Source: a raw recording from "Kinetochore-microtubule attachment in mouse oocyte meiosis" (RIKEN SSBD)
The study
The authors ask how the stability of kinetochore-microtubule attachments is regulated in space and time during meiosis I, including the part played by Aurora B/C kinases and by kinetochore phosphorylation.

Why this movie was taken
It is one raw recording of many, not chosen for what it shows, from a set in which the Aurora B/C inhibitor AZD1152 was added 3 h after nuclear envelope breakdown. The frame of addition is not recorded, and the set may include untreated controls, so treatment of this oocyte is unsure. It is one of two recordings in the session, probably consecutive parts. Left: confocal fluorescence, maximum projection of 17 planes 1.5 µm apart; green, mEGFP-CENP-C (kinetochores); magenta, H2B-mCherry (chromosomes). Right: transmitted light, middle plane only. 43 frames, about 5.07 min apart, 0 to 212.8 min; 0.119 µm per pixel, 30 µm field. The stage at the first frame is not recorded. Three frames are missing (black). Whole-field jumps are probably re-centring. Images are smoothed, with gamma 0.8 and fixed contrast per channel; bleaching is uncorrected. Projection hides depth, and microtubules are not labelled.

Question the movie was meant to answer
How do the positions and arrangement of kinetochores and chromosomes change over time during meiosis in an oocyte from this Aurora B/C inhibitor experiment?

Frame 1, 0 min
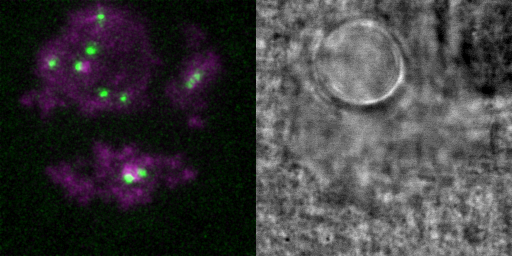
This fully grown mouse oocyte is still in prophase I, or at the very edge of leaving it. The smooth sphere about 10 µm wide is best read as its nucleolus, which normally disperses around nuclear envelope breakdown. H2B-mCherry marks diffuse chromatin wrapped over the nucleolus and in separate patches beyond it, not compact bivalents. CENP-C gathers in only about a dozen foci, several of them on the nucleolar chromatin. A mouse oocyte has 20 bivalents with 40 pairs of sister kinetochores, so most foci probably hold several clustered centromeres. The clear zone around the nucleolus suggests nucleoplasm, though the envelope itself is not distinct.

After breakdown, the chromosomes normally condense and a spindle assembles without centrioles. Homologous kinetochores must then attach to opposite poles, with each sister pair acting as one unit, before anaphase I separates the homologs. In other work, Aurora B/C phosphorylates kinetochore proteins and loosens microtubule attachments so that errors can be corrected; inhibiting it with AZD1152 should stabilise attachments, including wrong ones.

If breakdown is still ahead, addition 3 h later could fall only near the end of this recording or after it. Whatever its later treatment, the oocyte now probably shows its undrugged starting state.

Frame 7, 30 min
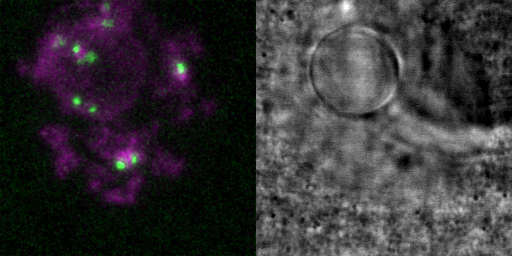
The oocyte remains in prophase I or its very last minutes. The nucleolus keeps its sharp outline and a diameter of about 10-11 µm, H2B-labelled chromatin is still diffuse, and CENP-C still sits in clusters rather than 40 separate kinetochore pairs.

The chromatin moves within this state, and not in one direction. The lower patch, with its bright pair of clusters, lies about 14 µm from the nucleolar centre until 10 min, comes to about 10 µm by 25 min, then backs off to about 11 µm by 30 min, while the foci on the nucleolar surface shift around it. Nuclear rotation or deformation by cytoplasmic forces would explain this better than kinetochore pulling, because the chromosomes remain uncondensed and scattered. Some clusters also change shape: the lateral row becomes one compact spot and a nucleolar focus becomes several, perhaps only through reorientation. The lower chromatin looks more broken up, possibly the start of condensation.

A large dark body with a curved boundary lies beside the nucleolus, and its edge sharpens from 10 min. It is probably an oil droplet left by microinjection, which could press on the nucleus.

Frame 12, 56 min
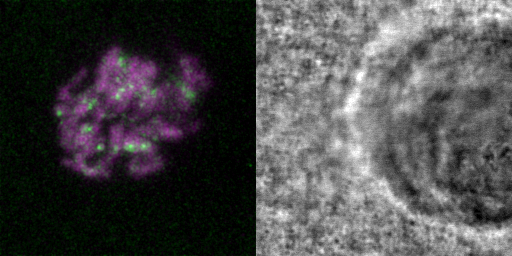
The oocyte has resumed meiosis, with nuclear envelope breakdown probably between 35 and 46 min. At 35 min the nucleolus is intact and a smooth outline, probably the envelope, still encloses it with the granule-free nucleoplasm. By 41 min that outline is no longer visible, and the nucleolus is smaller and irregular with H2B still rimming it; by 46 min it is undetectable. The moment of rupture falls between frames. Cyclin B-CDK1 normally drives both changes.

The lower chromatin patch moves back out to about 14 µm from the nucleolar centre by 35 min, so its earlier approach was a reversible shift within the nucleus and not the start of gathering. After breakdown the chromatin condenses into denser, strand-like bodies, and its two groups close the gap between them by 51 min. Their spread falls from about 23-25 µm to 15-19 µm, probably through loss of nuclear volume and forces from early microtubules or actin. CENP-C clusters break into smaller, more numerous foci from 41 min, so grouped centromeres are separating as bivalents individualise. The foci form no plate or axis, so a bipolar arrangement is not yet evident.

Three hours after this breakdown is about 215-226 min, so AZD1152 should come only after this recording ends.

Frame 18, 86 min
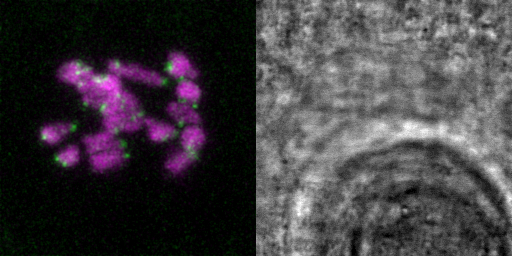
The oocyte is in early prometaphase I, and its bivalents become individually visible. From 56 to 71 min they thicken within one crowded mass, as H2B becomes denser and smoother. By 76 min lobes separate at the margin, and by 86 min several bivalents lie apart with empty cytoplasm between them, though a central group still overlaps. Total spread stays about 18-19 by 13-15 µm, so gaps open mainly through compaction and rearrangement rather than expansion.

From about 61 to 76 min many CENP-C foci face the interior while chromatin bulges outward, which fits reports that chromosomes sit around an early microtubule ball. At 86 min CENP-C caps both ends of some bivalents, including a rod about 6 µm long. Microtubules are probably beginning to stretch them, but tension or correct attachment cannot be read from shape alone. Their differing orientations show no common spindle axis.

The curved boundary shifts relative to the chromosomes; it might be an injection oil droplet.

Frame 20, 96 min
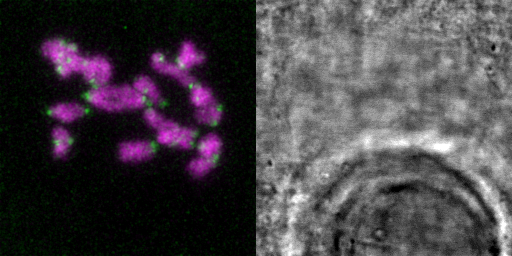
The oocyte continues through prometaphase, about 50-60 min after envelope breakdown, as its last crowded bivalents pull apart. The central H2B mass still overlaps at 91 min, but by 96 min it has split into smaller groups with clear cytoplasm between them. The longest span across the set rises only from about 20 to 21 µm by 91 min, then jumps to about 25 µm by 96 min, so separation now includes net outward movement. A growing microtubule mass pushing on chromosome arms would explain this. In other work on mouse oocytes, chromosomes move along the spindle surface toward the rim of the future equator and form a prometaphase belt before the homologs are stretched (PMC12457643); no belt is visible here.

CENP-C marks opposite ends of a lateral bivalent, and their projected separation rises from about 3.5 to 4.4 µm by 91 min, then holds. This could be stretching or tilting into the image plane. It and several others now lie roughly parallel, perhaps hinting at an emerging axis, but neighbours point elsewhere, so the oocyte has no clear bipolar alignment.

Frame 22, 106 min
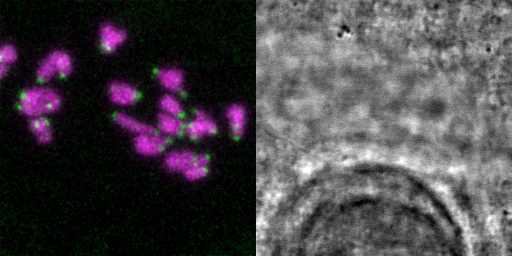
The oocyte is still in prometaphase, about 60-70 min after envelope breakdown, but its bivalents are now spreading fast and mostly in one direction. Their longest span rises from about 25 to 29.5 µm by 101 min and exceeds 30 µm by 106 min, when one chromosome is cut by the field edge, while their narrowest width stays near 16 µm. A gap of about 4 µm separates a smaller group from the rest. These changes in relative distance cannot come from re-centring.

Outward push from microtubules probably drives this, and its directional bias could mean the microtubule mass is elongating. This is not anaphase: CENP-C still marks opposite ends of several intact bivalents. On one, foci about 4 µm apart project beyond the chromatin, suggesting poleward pull on centromeres. Several bivalents in the larger group now tilt alike, strengthening the hint of a local axis, but others point elsewhere and no belt or plate has formed.

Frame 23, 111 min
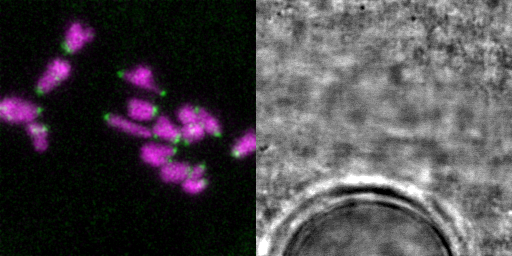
The oocyte remains in prometaphase, and some bivalents now appear to be under opposing pull. In the bivalent whose CENP-C foci project beyond its chromatin, focus separation rises from about 4.3 to 5.5 µm, and H2B tapers into a thin tip behind each focus. Force applied at both centromeres while chiasmata hold the homologs together explains this better than tilting alone. The thin rod below also lengthens, from about 5.4 to 6.1 µm, and the two axes come to lie almost parallel.

Tension is not general: a plump neighbour shows CENP-C at only one end, and several others carry foci on one side. They may be unattached, attached toward one pole, or hiding a second focus in projection.

Bivalents shift several micrometres relative to one another, in different directions, so they are still being individually transported. They now reach both sides of the field, more than 30 µm apart, leaving the full spread unmeasured. No plate has formed.

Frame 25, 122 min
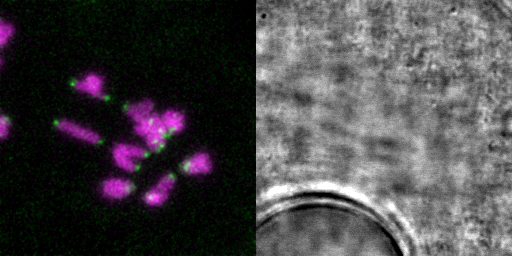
The oocyte remains in prometaphase, about 75-85 min after envelope breakdown, and its bivalents are still far from uniformly bioriented. The bivalent I read as stretched shortens: its CENP-C separation falls from 5.5 to about 4.5 µm by 117 min and 4.3 µm by 122 min. The pull I inferred was therefore not sustained, or part of the change was tilt. The thin rod holds near 6 µm, and both bivalents stay parallel.

Elsewhere, one bivalent opens by 122 min into a V, with CENP-C at both tips, about 2 µm apart and facing the same way. Several neighbours also turn their foci toward the same chromatin-poor strip, with arms pointing away. Their kinetochores may be engaging a shared microtubule bundle or pole, making the V a candidate for both homologs attaching to one side, though projection could mimic this.

The plump neighbour probably joins the crowded group by 117 min. Most of the separated group leaves view mainly through re-centring, so no plate can be assessed across the full set.

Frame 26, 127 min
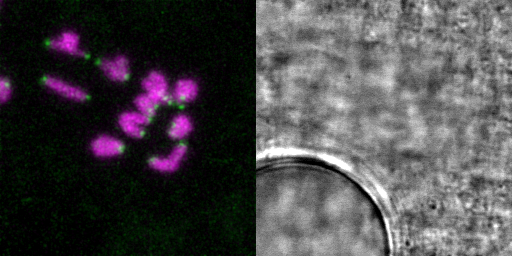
The oocyte remains in prometaphase, about 80-90 min after envelope breakdown, and its bivalents seem to be dividing into two kinds of arrangement. One bivalent parts from the crowded group, its distance from the V growing by about 4 µm, and becomes readable: CENP-C caps both ends, nearly 4 µm apart. It stays about 6 µm from the stretched bivalent, closing by only about 0.5 µm, so the two move away from the crowd together. It lies within about 10° of that bivalent and the thin rod, so these three share a local axis, consistent with opposing pulls on homologs.

Most of the remaining bivalents in view surround a chromatin-free pocket a few micrometres wide, with CENP-C facing inward and arms outward. The V persists with its foci still about 2 µm apart, and the lower bivalent opens into a bent shape whose two tips face the pocket. A microtubule focus or pole there would explain this, making one-sided attachment of some homolog pairs more plausible. An end-on view of a chromosome ring around microtubules could look similar in projection. No plate is visible.

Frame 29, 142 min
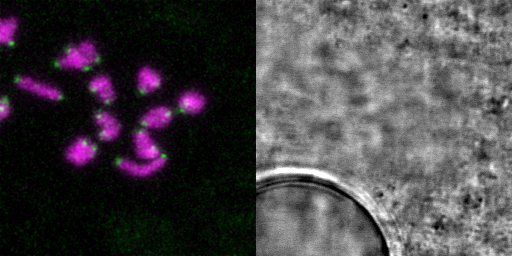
The oocyte remains in prometaphase, about 95-105 min after envelope breakdown, and its bivalents are rearranging individually. The stretched bivalent and its neighbour slide together along their shared axis, their centres closing from about 6 to 1.5 µm until they overlap side by side in projection. Microtubules shifting them toward a common midpoint could be local congression, but the parallel thin rod stays at about 5.7 µm long and apart from them.

The pocket is invaded by chromosomes by 132 min and the surrounding ring then disperses, which weakens my idea of a stable pole there. The bent bivalent's CENP-C foci separate from about 4.0 to 5.5 µm, with a dip at 137 min, as it opens into a shallow arc. Opposing pulls now look more likely for it than one-sided attachment, although tilt could contribute. The V overlaps a neighbour by 137 min, so its identity is lost.

Other bivalents still carry CENP-C mainly on one side, and no plate has formed.

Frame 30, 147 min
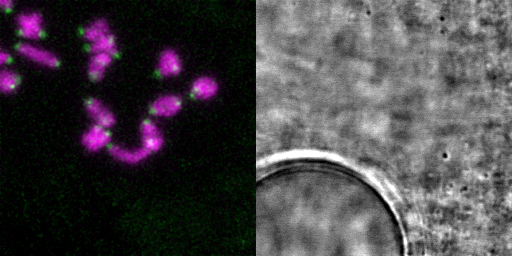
The oocyte remains in prometaphase, about 100-110 min after envelope breakdown, with bivalents still finding places individually. The side-by-side pair keeps two CENP-C foci on each flank, about 3.7 µm across each bivalent, so opposing pulls on both remain plausible. This could be the start of local alignment, but the thin rod drifts from about 6 to 7.4 µm from the pair and shortens in projection to about 5 µm, so it is not joining them.

A chromatin-free space has reopened, bordered by a U of bivalents. Several now lie along its edge with CENP-C at both ends, rather than pointing their kinetochores inward. This suits chromosomes resting on the surface of a microtubule mass better than attachment to one central pole, though projection leaves it unsure. The arc-shaped bivalent slides about 2.5 µm relative to its neighbours; one end now overlaps another bivalent, hiding its focus separation. Two outer bivalents still carry foci mainly on their inward sides, and no full plate exists.

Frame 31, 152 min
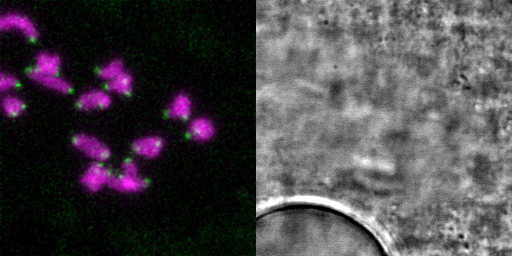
The oocyte remains in prometaphase, about 105-115 min after envelope breakdown, with bivalents still moving and turning individually rather than converging on an equator. The bivalent below the side-by-side pair swings from steep to nearly horizontal, and now shows CENP-C near both ends, about 2.6 µm apart. Microtubules pulling on one of its kinetochores or pushing its arms could turn it this way.

Stretch is still unsteady. Across the pair, CENP-C separation stays near 3.5 µm in one bivalent but falls from about 3.7 to 2.7 µm in the other. The arc-shaped bivalent loses its drawn-out bow and looks shorter and straighter. Both changes fit relaxation after changing attachments, although tilting could mimic it.

The U tightens slightly, its two sides closing from about 8 to 6.5 µm, while the two outer bivalents approach each other without joining it. A plump bivalent settles against the thin rod, its foci on the rod-facing side, but the rod stays nearly 8 µm from the pair. No plate has formed.

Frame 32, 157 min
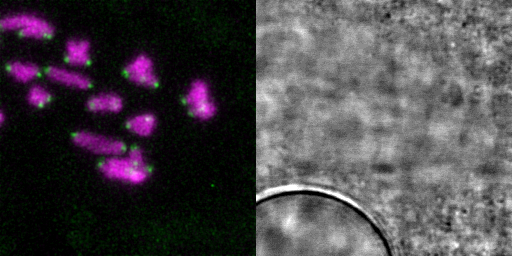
The oocyte is still in prometaphase, about 110-120 min after envelope breakdown, but a common direction of pull is becoming more plausible. A bivalent on the rim of the former U changes most: its CENP-C separation rises from about 3.8 to 6.0 µm, while its H2B body becomes longer and fainter, with foci at the extreme tips. Opposing pull on the homologs, still linked by chiasmata, could do this in one interval; rotation into the image plane could contribute.

This bivalent, the thin rod (steady near 5.5 µm) and several neighbours now have centromere axes within about 20° of one another, stronger evidence than before for a shared spindle axis. Their centres remain scattered along that axis, so biorientation seems to be advancing without a plate.

The plump bivalent moves off the thin rod, so its settling there was brief. The two outer bivalents now overlap in projection, with CENP-C still mainly facing inward, so they show no clear biorientation.

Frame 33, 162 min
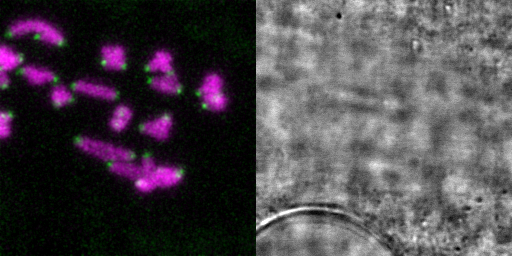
The oocyte is still in prometaphase, about 115-125 min after envelope breakdown, and the shared axis inferred at 157 min persists even though its bivalents keep moving. The rim bivalent does not relax: its CENP-C separation rises from about 6.1 to 6.6 µm, and the thin rod holds above 5 µm. The side-by-side pair becomes resolvable again, each member with CENP-C on both flanks. These four and a bivalent beyond the rod now align within about 10°, favouring sustained opposing pulls over chance tilting.

Position along that axis is less settled. The thin rod's offset from the rim bivalent falls from about 5.4 to 2.8 µm, but the rim bivalent's offset from the pair grows, so there is no common equator yet.

Biorientation also remains uneven. A short bivalent turns about 60° off the axis, its foci closing from 2.6 to 1.4 µm and overlying chromatin, probably partly by tilting in depth. The outer bivalents still show CENP-C facing inward. In the lowest group the chromatin extends from about 6 to 8.5 µm, through sliding or stretching that overlap conceals.

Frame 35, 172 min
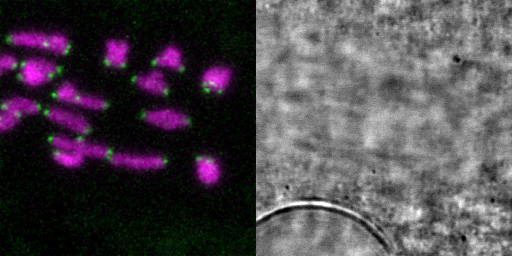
The oocyte remains in prometaphase, about 125-135 min after envelope breakdown, and more bivalents are biorienting before they congress. A wedge-shaped bivalent, with CENP-C 3.2 µm apart at 162 min, turns onto the shared axis and stretches to 4.7 and then 5.5 µm, its H2B tapering behind both foci. The short off-axis bivalent probably swings back too, its foci opening from about 1.4 to over 4 µm by 167 min. Such sustained opening in two neighbours favours newly balanced pulls, although tilt could add to it.

Alignment across the axis worsens locally. An elongated bivalent emerges from the lowest group, possibly the former arc, and slides along the rim bivalent until the two lie nearly end to end, each about 7 µm long, so opposing pull does not fix their position. The thin rod is not part of this: it stays above the rim bivalent, now overlapped by a compact neighbour.

The lowest group's extension at 162 min now looks like overlap, because a compact bivalent probably left it by 167 min. That bivalent and the outer pair carry CENP-C mainly on their inward sides; they may not be bioriented, or their arms may simply hang outside the spindle. No plate is visible.

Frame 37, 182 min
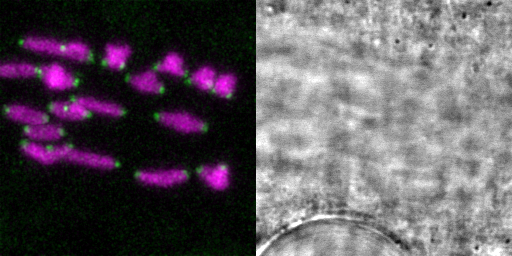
The oocyte is still in prometaphase, about 135-145 min after envelope breakdown, and biorientation is spreading without congression. The compact bivalent beyond the elongated lower bivalent changes most: its CENP-C foci open from between 1 and 1.5 µm to about 2.9 µm by 177 min and hold there, roughly along the shared axis, while its H2B bulges outward. Its kinetochores probably began engaging opposing microtubules, though turning in depth could contribute. A bivalent on the spindle surface can thus have its centromeres pulled apart along the axis while its arms hang outside. Two upper neighbours look similar, with foci about 2 and 3.8 µm apart.

The wedge-shaped bivalent remains stretched at 5.3-6 µm, so its opposing pull seems sustained. The outer pair, overlapping at 172 min, resolves into two bodies.

Axial positions stay unequal. The rim bivalent and the elongated lower bivalent slide from near contact to a gap of about 2.5 µm, and the bivalents in view still spread over more than 25 µm, so no plate has formed.

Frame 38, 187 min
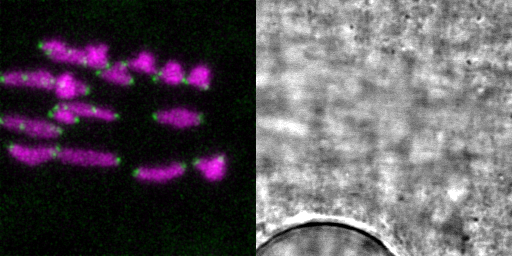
The oocyte is still in prometaphase, about 140-150 min after envelope breakdown, and its bivalents are sliding along the spindle axis as a local group. Five upper bivalents shift together by about 3 µm toward the larger group, relative to the wedge-shaped bivalent and the elongated lower one, closing the roughly 1.5 µm gap to their upper neighbour. Such coordinated movement suggests they share antiparallel microtubule bundles, along which motors or imbalanced kinetochore forces could move them. This could be local congression, but in the lowest file the elongated bivalent does not rejoin the rim bivalent.

Their CENP-C foci remain on opposite sides along the axis while they travel, about 2.5-4 µm apart, so probable biorientation seems compatible with movement. Tension also appears sustained elsewhere: the wedge-shaped bivalent and the elongated lower one still span about 5.5-6 µm, with small changes that could reflect tilt. Neighbouring bivalents lie in parallel files, some end to end, instead of side by side at an equator, so no plate has formed.

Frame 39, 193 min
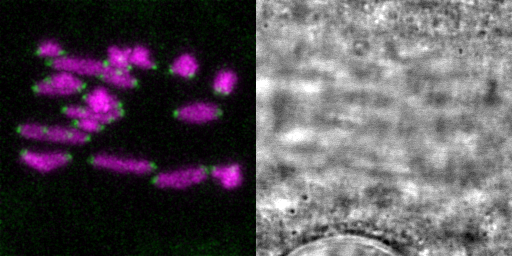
The oocyte is still in prometaphase, about 145-155 min after envelope breakdown, and its local groups are not stable: the five upper bivalents no longer travel as a unit. Two gaps in that row widen from about 3.3 to 5.3 µm, which weakens my local-congression reading. The rim bivalent instead slides about 2 µm along the axis, leaving its neighbour and closing its gap with the elongated lower bivalent again. Unequal poleward forces or motor-driven sliding could explain such reversals.

The rim bivalent still spans about 7.5 µm and the wedge-shaped one about 5.4 µm, so strong opposing pull does not hold them at an equator. The outermost compact bivalent's CENP-C foci close from about 2.4 to 1.1 µm, by lost tension or turning.

Nearly all bivalents seem to be in view, spread about 26 µm along the axis, mostly at one side with a smaller group beyond. Faint streaks parallel to them in the granule-poor cytoplasm probably mark the spindle. Intact bivalents with paired foci rule out axial separation of homologs, so this is not anaphase.

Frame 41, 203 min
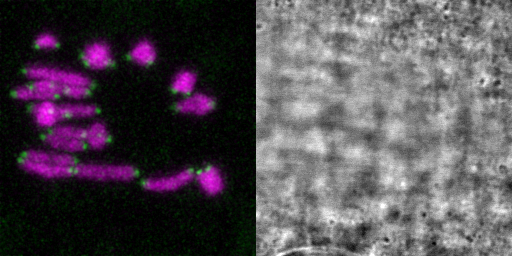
The oocyte is still in prometaphase, about 155-170 min after envelope breakdown, but congression is now convincing on one side. Relative to the lowest bivalent of the main group, two outlying plump bivalents travel about 5 µm inward along the axis, mostly after 198 min, and the rim bivalent slides in by about 2.5 µm until it touches that bivalent end to end. At least seven bivalents in the main group now lie side by side, their centres within about 4 µm. Two plump neighbours overlap into one body with four CENP-C foci.

The rim bivalent stays about 7.3 µm long while moving, so motors sliding it or slightly unequal poleward pulls could move it without loss of biorientation. Plump bivalents keep their foci toward the spindle and arms outside, as expected for chromosomes gliding along its surface.

The wedge-shaped bivalent stays behind, about 17 µm from the main group, and shortens to about 4.5 µm, perhaps through lost tension or tilt. This is a partial plate, with stragglers along both edges.

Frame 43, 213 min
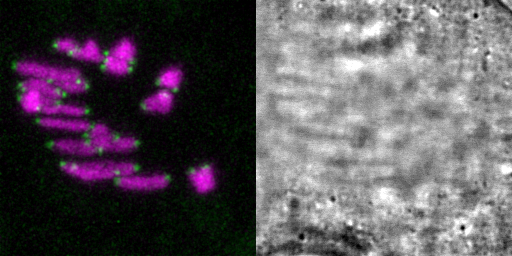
The oocyte ends this recording in prometaphase, about 165-180 min after envelope breakdown, with congression now reaching the stragglers. The lowest bivalent and the rim bivalent, end to end at 203 min, slide past each other until they overlap side by side, shrinking their combined span from about 14 to 9 µm. After 208 min the elongated lower bivalent leaves its compact neighbour, opening a gap of about 2.5 µm, and travels about 3.5 µm inward to overlap the rim bivalent's end. It still spans about 6 µm, so it moves without losing apparent opposing pull.

The wedge-shaped bivalent also moves inward, by about 4.5 µm relative to the rim bivalent, but its CENP-C foci close from 4.5 to about 3 µm as it turns, through lost tension or tilt. Two compact bivalents lag behind. The main group forms a slanted band, its lower members displaced along the axis, so the plate remains incomplete.

Homologs stay joined. With AZD1152 expected after about 215 min, this recording most likely shows undrugged biorientation and congression, not inhibitor effects.

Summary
In meiosis I, spindle microtubules must capture homologous kinetochores from opposite poles while chiasmata hold each bivalent together. This oocyte starts in prophase I, with diffuse H2B chromatin around an intact nucleolus and centromeres clustered into about a dozen CENP-C foci. The nucleolus disappears between 35 and 46 min, probably around envelope breakdown. Centromere clusters split, and chromatin condenses into bivalents that become individually visible by 76-86 min.

Between 91 and 106 min the bivalents disperse, mainly in one direction, their longest span rising from about 21 to over 30 µm, probably pushed by a growing microtubule mass. Until about 152 min they turn and slide individually, and stretching is often brief. From 157 min CENP-C pairs increasingly share one axis, and several bivalents stay stretched, suggesting balanced opposing pulls. Local groups form and break up before congression becomes convincing at 203-213 min. The oocyte ends in prometaphase with a partial, slanted plate, compact stragglers and homologs still joined.

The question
The movie partly answers it. Kinetochores go from clusters (0 min) to separate foci on dispersed bivalents (106 min), then to pairs along a common axis (157-172 min), while bivalents gather into an incomplete plate (203-213 min). The sequence is clear, but individual attachments are not: microtubules are unlabelled, projection hides tilt, and bivalents leave view, especially at 111-187 min. The movie does not show an inhibitor effect. If breakdown occurred at 35-46 min, addition 3 h later falls at about 215-226 min, after the last frame. Two sibling first-part recordings also start in prophase and stop at about 198-213 min, which fits addition at the break between parts. It most likely records the undrugged stage; anaphase and segregation accuracy are not covered.

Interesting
1. Apparent biorientation precedes congression. At 172 min the rim bivalent and an elongated bivalent from the lowest group are stretched but nearly end to end, and the rim bivalent stays about 7 µm long while moving inward by 203 min. Balanced tension may not set position. Pace also varies: one sibling forms a plate-like band by about 165 min, while another still has a ring of mostly unaligned bivalents at 198 min. Fairly confident; test with labelled microtubules, 3D kinetochore tracking and inhibition of chromosome-moving kinesins.

2. Bivalents differ consistently in form: thin rods carry CENP-C at their tips, whereas plump ones face CENP-C toward the spindle with arms outside, and the last stragglers are compact. Chiasma position, chromosome size or attachment state could explain this. Moderately confident of the forms, not the cause; test with chromosome-specific labels, chiasma mapping and cold-stable microtubule staining.

3. Early stretch can reverse: one CENP-C pair opens from 4.3 to 5.5 µm by 111 min, then returns by 122 min. Attachments may be turning over, possibly through Aurora B/C. Low confidence because of tilt; test with 3D distances and inhibitor added at that stage.

